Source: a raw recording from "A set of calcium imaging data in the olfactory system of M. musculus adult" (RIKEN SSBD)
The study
Two-photon GCaMP imaging in living adult mice, at sensory neuron cell bodies, their axon terminals in glomeruli, and mitral/tufted cells, comparing activity during nasal airflow (natural breathing, artificial sniffing or continuous flow) and during odors at several dilutions.

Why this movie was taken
It is one of many recordings, a narrow strip scanned at about 28 Hz to follow single sniff cycles. The mouse is tracheotomized, with artificial sniffing (inferred, one cycle per 0.6 s). GCaMP3 (brighter when calcium rises) is in mitral/tufted cells, probably dendrites in glomeruli (inferred). Odor: valeraldehyde 1:100 (inferred from the file label) for 12 s; onset was not recorded and is inferred at about 55 s, so offset would be about 67 s. Both panels show the same 509 x 24 µm strip. Top: fluorescence, lightly smoothed. Bottom: dF/F against the 48-53 s mean, blurred 4 µm: black no change, red +30%, yellow +80%, white +150% or more, blue -25%, cyan -50%. Detector offset is not subtracted; motion and bleaching are uncorrected. Frames are 0.106 s apart, each the mean of 3 scans, covering 48.0-75.9 s of 81 s. No breathing trace.

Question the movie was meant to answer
Does the calcium signal in this strip change around the odor exposure, and if so where, when and in which direction, and does it vary with the sniff cycle?

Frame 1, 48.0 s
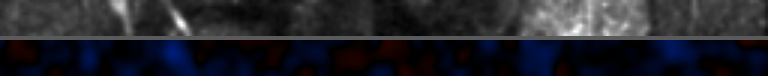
Mitral and tufted cells, the output neurons of the olfactory bulb, fill this strip with GCaMP3, whose brightness reports calcium. Each usually sends one primary dendrite into a single glomerulus, where it branches into a tuft and receives glutamate from the axons of sensory neurons that share one receptor type. Spikes and synaptic input raise dendritic calcium, while periglomerular and granule cells inhibit the same neurons, so an odor can push a cell up or down. The brightest, mottled patch is probably one such tuft, dense with fine branches, and the two thin, bright processes well away from it look like dendritic shafts; the dimmer, grainy areas may be other glomeruli with less sensor or lower resting calcium. The experiment will ask whether valeraldehyde changes this activity beyond what rhythmic airflow alone evokes, since sensory neurons also respond to airflow in other work.

At present the cells are in their pre-odor state, still driven by artificial sniffs. Calcium lies close to the baseline mean everywhere, with only weak, scattered rises and dips and no glomerulus standing out. Slight dips along one shaft and at the tuft's edge could reflect sniff phase, but small tissue movements or noise would look the same in one frame.

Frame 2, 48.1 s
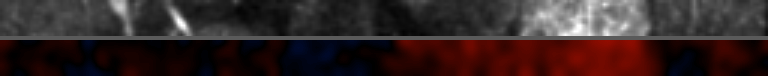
The tuft's mitral and tufted dendrites have just raised their calcium together, well before the inferred odor onset, so this is probably a response to an artificial sniff. Within about 0.1 s, the whole bright tuft goes from baseline to a rise of about 13%, while its fine branches keep their positions, which argues against a sideways tissue shift, though not a change in focus. Airflow probably makes the sensory axons release glutamate almost in unison, through mechanical sensitivity or traces of odor in the air. In other work, airflow alone activated sensory axons in about half of the glomeruli, and mitral cell dendrites in about 80% (PMC13116878, citing earlier studies). External tufted cells and dendritic coupling could then spread the excitation through the glomerulus.

The rise stops fairly sharply at the tuft's far border but extends more weakly, at about 8%, into the dim tissue on the side facing the shafts, perhaps a neighboring glomerulus or out-of-focus dendrites. The two shafts and the tissue around them stay near baseline, so the drive is not uniform. Return of this rise every 0.6 s or so would support sniff coupling.

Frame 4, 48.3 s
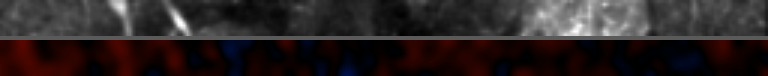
The tuft's dendrites lose their extra calcium signal within about 0.2 s. The rise weakens patchily across the tuft, then returns close to the baseline mean, and the weaker rise in the dim tissue toward the shafts fades with it. If this is calcium, the sensory axons' glutamate release was probably brief, and pumps and exchangers are clearing calcium while periglomerular inhibition may be cutting the excitation short. Such a quick reset would let the glomerulus report each sniff separately. Because the baseline averages over sniff cycles, this return means average activity, not silence.

The tuft has lost only about a tenth of its brightness, which GCaMP3 can follow: its signal decays over roughly 0.2 s in beating heart cells (PMC4630588). A brief focus shift remains possible, although the branches stay in place. Both shafts now reach 6 to 9% above baseline just as the tuft returns to it, so their calcium may peak later in the sniff. The tissue at the shaft end is also slightly raised, so one cycle cannot establish a delayed response. Recurrence at the sniff period remains the key test.

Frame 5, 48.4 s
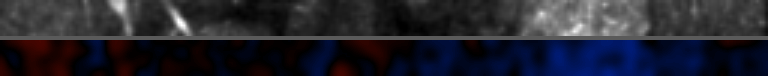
The tuft's mitral and tufted dendrites have passed through baseline and are falling toward a trough, probably the low-calcium phase between artificial sniffs. The signal drops across nearly the whole tuft to about 8% below the mean, about 0.3 s after the rise, which fits half of a 0.6 s cycle. Since the baseline averages sniff peaks and troughs, calcium can go below it simply because glutamate release has paused and pumps keep clearing calcium. Periglomerular inhibition may deepen the fall, but this dip does not demonstrate it.

The dimming spreads weakly, at about 3%, into dim tissue on both sides. The shafts have not yet followed: one is still about 5% above its mean and the other is at its mean, as if their calcium lagged the tuft's by a fraction of a sniff. The branches stay in place. A total swing of some 20% in 0.3 s is within reach of GCaMP3, but tissue moving in and out of focus with each sniff could still add to it. A rebound within about 0.3 s would support the rhythm but would not by itself separate calcium from such motion.

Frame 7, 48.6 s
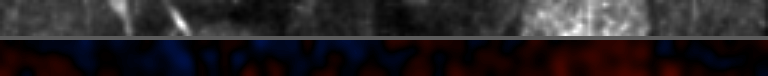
The tuft's mitral and tufted dendrites rebound from the trough, probably because the next artificial sniff has triggered another volley of glutamate from the sensory axons. The tuft first sinks to about 12% below its mean, with the dip broadening into dim tissue on both sides, then swings within about 0.1 s to roughly 4% above it. This second rise crosses the mean about 0.5 s after the first rise was seen and has not reached the earlier 13%, so it is probably still climbing. That is compatible with a 0.6 s cycle, though two rises cannot establish a rhythm.

The fall from peak to trough took about 0.4 s, and the tuft has regained most of that loss in a single frame. A faster rise than fall suits calcium entering quickly through synaptic receptors and voltage-gated channels and being cleared more slowly, so it slightly favors calcium over smooth focus drift; an abrupt sniff-linked movement could still mimic it. The rise again extends weakly toward the shafts and largely fades past the far border. The shafts sit 2 to 5% below their mean while the tuft is already rising, again as if they followed it with a short delay.

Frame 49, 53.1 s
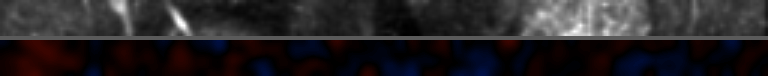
The mitral and tufted dendrites are still in their pre-odor state, and the tuft's calcium has now cycled with every artificial sniff. From 48.6 to 53.1 s it peaks every 0.60 s, swinging between about 10% above its mean and 13 to 15% below, with the peaks sinking slightly over these seconds. Each sniff probably brings a burst of glutamate, followed by calcium clearance. The same fine branches brighten in proportion at each peak, and the tuft moves less than 0.1 µm with the sniff. Both argue that the swing is mostly calcium rather than movement in or out of focus.

The dim tissue on the shaft side swings with the tuft and stops at a fairly consistent edge, so it may be a neighboring glomerulus sharing the airflow drive, or out-of-focus dendrites. The dim patch beyond that edge shows no comparable swing, while tissue past the tuft's far border swings weakly and in step.

The two shafts also follow the sniff, by about 5 and 8% either way, but about 0.1 s behind the tuft. They probably belong to cells whose glomeruli lie outside this strip and are excited later in the cycle.

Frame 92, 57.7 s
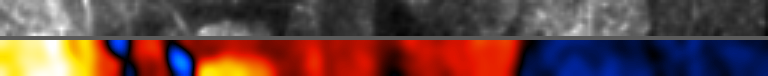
The strip's mitral and tufted cells have split into excited and suppressed groups, probably because valeraldehyde reached the nose at about 55.1 s. The shaft-end glomerulus, the dome-shaped patch beside the second shaft and the bright tuft's neighbor all start up at about 55.1 s, their half-rises within 0.1 s of each other. The first reaches +120% within 0.5 s and about +150% in places, the dome patch about +75% and the neighbor about +30% at sniff peaks. Their receptors probably bind this odor, so sustained glutamate release keeps dendritic calcium high.

The tuft goes the opposite way more slowly, and by 57.7 s cycles between roughly -9% and -24%. Its peaks come about 0.1 s earlier in the sniff than before. Its neighbor rises across a sharp border, so that tissue is probably a separate glomerulus. Inhibition through periglomerular and short-axon cells could suppress the tuft, although reduced sensory input would look similar; bleaching cannot explain opposite signs.

Both shafts lose calcium gradually, the second first, half gone by about 56.2 s; the other brightens briefly and halves near 57 s. In another trial of the same strip the second shaft stayed bright while the first dimmed, so focus cannot explain it; their cells were probably active at rest and are now inhibited.

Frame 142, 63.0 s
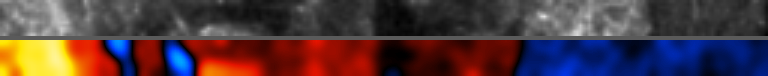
The mitral and tufted cells have settled into a sustained odor state, about 8 s after valeraldehyde arrived, with the weaker excitation fading. The shaft-end glomerulus slips from about +130% to near +105%, the dome-shaped patch from about +60% to +40%, and the bright tuft's neighbor from about +20% to +9%, all averaged over the sniff. Sensory neurons probably adapt, and circuit feedback may trim the drive; the strongest input holds up best. Its sniff ripple is growing as its mean falls, from about 7 to 12% either way, as if a saturated response were regaining room to move.

The tuft remains suppressed, deepest at about 60 s, when it cycles between -29% and -13%, and slightly recovered, between about -25% and -8%, by 63.0 s. It still follows every sniff, ahead of the dome patch by about 0.06 s and of the shaft-end glomerulus by 0.15 s or more, so suppression has lowered its mean calcium without abolishing the sniff drive. In other work, blocking GABA-B receptors did not remove such suppression (PMC8578712), so less release from sensory axons is unlikely to be the whole cause.

Both shafts stay dim and nearly lose their sniff ripple. The tissue's slow drift, under 1 µm, continued after they had dimmed, so lasting inhibition explains this better than displacement.

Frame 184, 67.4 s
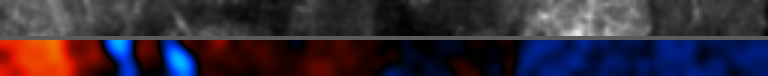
The excited mitral and tufted cells are losing their odor drive, probably because valeraldehyde has just been shut off, as the inferred offset near 67 s would predict. Their dendrites held a slowly sagging plateau until about 66.9 s. The shaft-end glomerulus then drops from about +94% to +40% and the dome-shaped patch from about +45% to +4%, within roughly half a second. That is too abrupt for adaptation or bleaching and fits glutamate release stopping while calcium is cleared and GCaMP3 decays.

The next artificial sniff still raises calcium in the bright tuft, from about -24% to baseline, above its odor-period peaks of -4 to -13%, before it falls to about -9%. The tuft's neighbor also rises with this sniff, but only to +9% instead of about +16%, while the shaft-end glomerulus and the dome patch keep falling through it. Airflow apparently continues without odor. The tuft may be escaping lateral inhibition, though one cycle cannot show this.

The shafts remain dim after the excitation has begun to collapse, so whatever holds their calcium down outlasts the odor drive to these glomeruli, as slowly decaying inhibition would.

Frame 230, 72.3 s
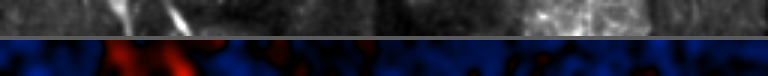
With the odor drive gone, the mitral and tufted cells have largely returned to their airflow-driven state about 5 s after the inferred offset. The shaft-end glomerulus reached baseline by about 68.3 s and now lies about 6% below it, as does the dome-shaped patch. Adapted sensory neurons or lingering inhibition could cause that undershoot, and bleaching could contribute, although it cannot explain the shafts, which now exceed baseline.

The bright tuft swings from about -20% to +3% with each sniff. Its peaks exceed those during odor, and their timing within the sniff has moved most of the way back from its odor-period advance of about 0.1 s. Most suppression has therefore lifted, as expected if odor-driven lateral inhibition has ended.

Both shafts regain their calcium gradually and in sniff-sized steps. The second starts at about 67.8 s, roughly a second after the excitation began to collapse, and is back to its resting level by about 69.1 s; the first takes until about 70.5 s. They then overshoot by about 10% on average, swinging with each sniff about 0.1 s behind the tuft. Such stepwise, unequal recovery is what cells released from inhibition and re-excited by each sniff would show, and not what refocusing would do.

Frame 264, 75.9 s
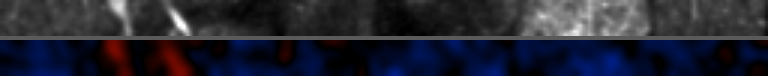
The mitral and tufted cells have stayed in their airflow-driven state, about 9 s after the inferred odor offset, with no late rebound. The bright tuft runs through another sniff cycle of 0.6 s, falling to about -19%, rising over some 0.2 to 0.3 s to just above baseline, then starting down again. Each sniff probably still brings a burst of glutamate, and the calcium it raises is then cleared. The dim tissue between the dome-shaped patch and the tuft's neighbor stays near baseline while the tuft is lowest, so the swing is confined to particular glomeruli, which argues against uniform focus movement.

The shaft-end glomerulus remains about 5% below baseline, and the tuft's peaks, at +3 to +5%, are lower than the +9 to +13% before odor. The tissue past the tuft's far border, lowered during odor, has been climbing back, and the shafts remain above baseline on average, so bleaching alone does not fit. A slow recovery from inhibition probably contributes, although the tuft was already declining slightly before the odor, so drift or some bleaching remains possible.

The shafts dip to about baseline at their minimum, about 0.1 s after the tuft's, so they keep their own later place in the sniff.

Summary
Mitral and tufted cells receive glutamate from sensory axons in glomeruli, while local interneurons can inhibit them. From 48 to 55 s the bright tuft's dendritic calcium rose and fell by about 12% either way every 0.60 s, probably with each artificial sniff; its neighbor swung with it, and two shafts followed about 0.1 s later. At about 55.1 s the shaft-end glomerulus, the dome-shaped patch and the tuft's neighbor rose almost together, the first by over 120% within half a second, as expected if their receptors bind valeraldehyde. The tuft sank over several seconds, still oscillating, and both shafts lost most of their signal over about 2 s. Excitation then declined slowly, probably through sensory adaptation or circuit feedback. It collapsed from about 66.9 s, and the shaft-end glomerulus was near baseline by about 68.3 s, presumably as glutamate release stopped and calcium was cleared. The shafts recovered in sniff-sized steps from about 67.8 s. The tuft's suppression largely lifted, and its swings continued to 75.9 s.

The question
Yes, the signal changes with the odor and varies with the sniff cycle. Calcium rises in the shaft-end glomerulus, the dome patch and the tuft's neighbor from about 55.1 to 66.9 s, matching the inferred 12 s exposure, and falls in the tuft, the tissue beyond it and both shafts. The tuft swings every 0.60 s throughout, about 12% either way before odor, 8 to 9% during and 12% after. Its branches keep their pattern, and regions peak at different times, so sniff-linked focus movement is at most a small part. Without a breathing trace, absolute sniff phase is unknown. Three other trials of the same strip repeat the pattern, except that in one the second shaft stayed bright.

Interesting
First, the tuft's peaks move about 0.1 s earlier in the sniff as soon as odor arrives and largely return afterward, in all four trials. Odor may shift the timing of sensory input, or inhibition arriving within each sniff may cut the tuft's response short. The shift is clear, its cause uncertain; imaging the sensory terminals with a recorded airflow trace would separate these.

Second, the glomerulus most excited by odor had almost no rhythm beforehand, while the strongly rhythmic tuft was suppressed; the tuft's neighbor, however, was both rhythmic and excited, so airflow and odor drive are not simply opposed. The shaft-end glomerulus's sniff ripple grew from about 7 to 12% either way as its plateau sagged, perhaps because strong early input saturated receptors, dendritic calcium or GCaMP3. Lower concentrations and a faster sensor would test this.

Third, both shafts behave like cells active at rest that odor silences. They dim and recover gradually, at different rates, and in one trial only the first dimmed, so a shared focus shift cannot explain them. I am fairly sure this is calcium, less sure that it is inhibition; blocking GABA receptors and tracing the shafts to their glomeruli would help.

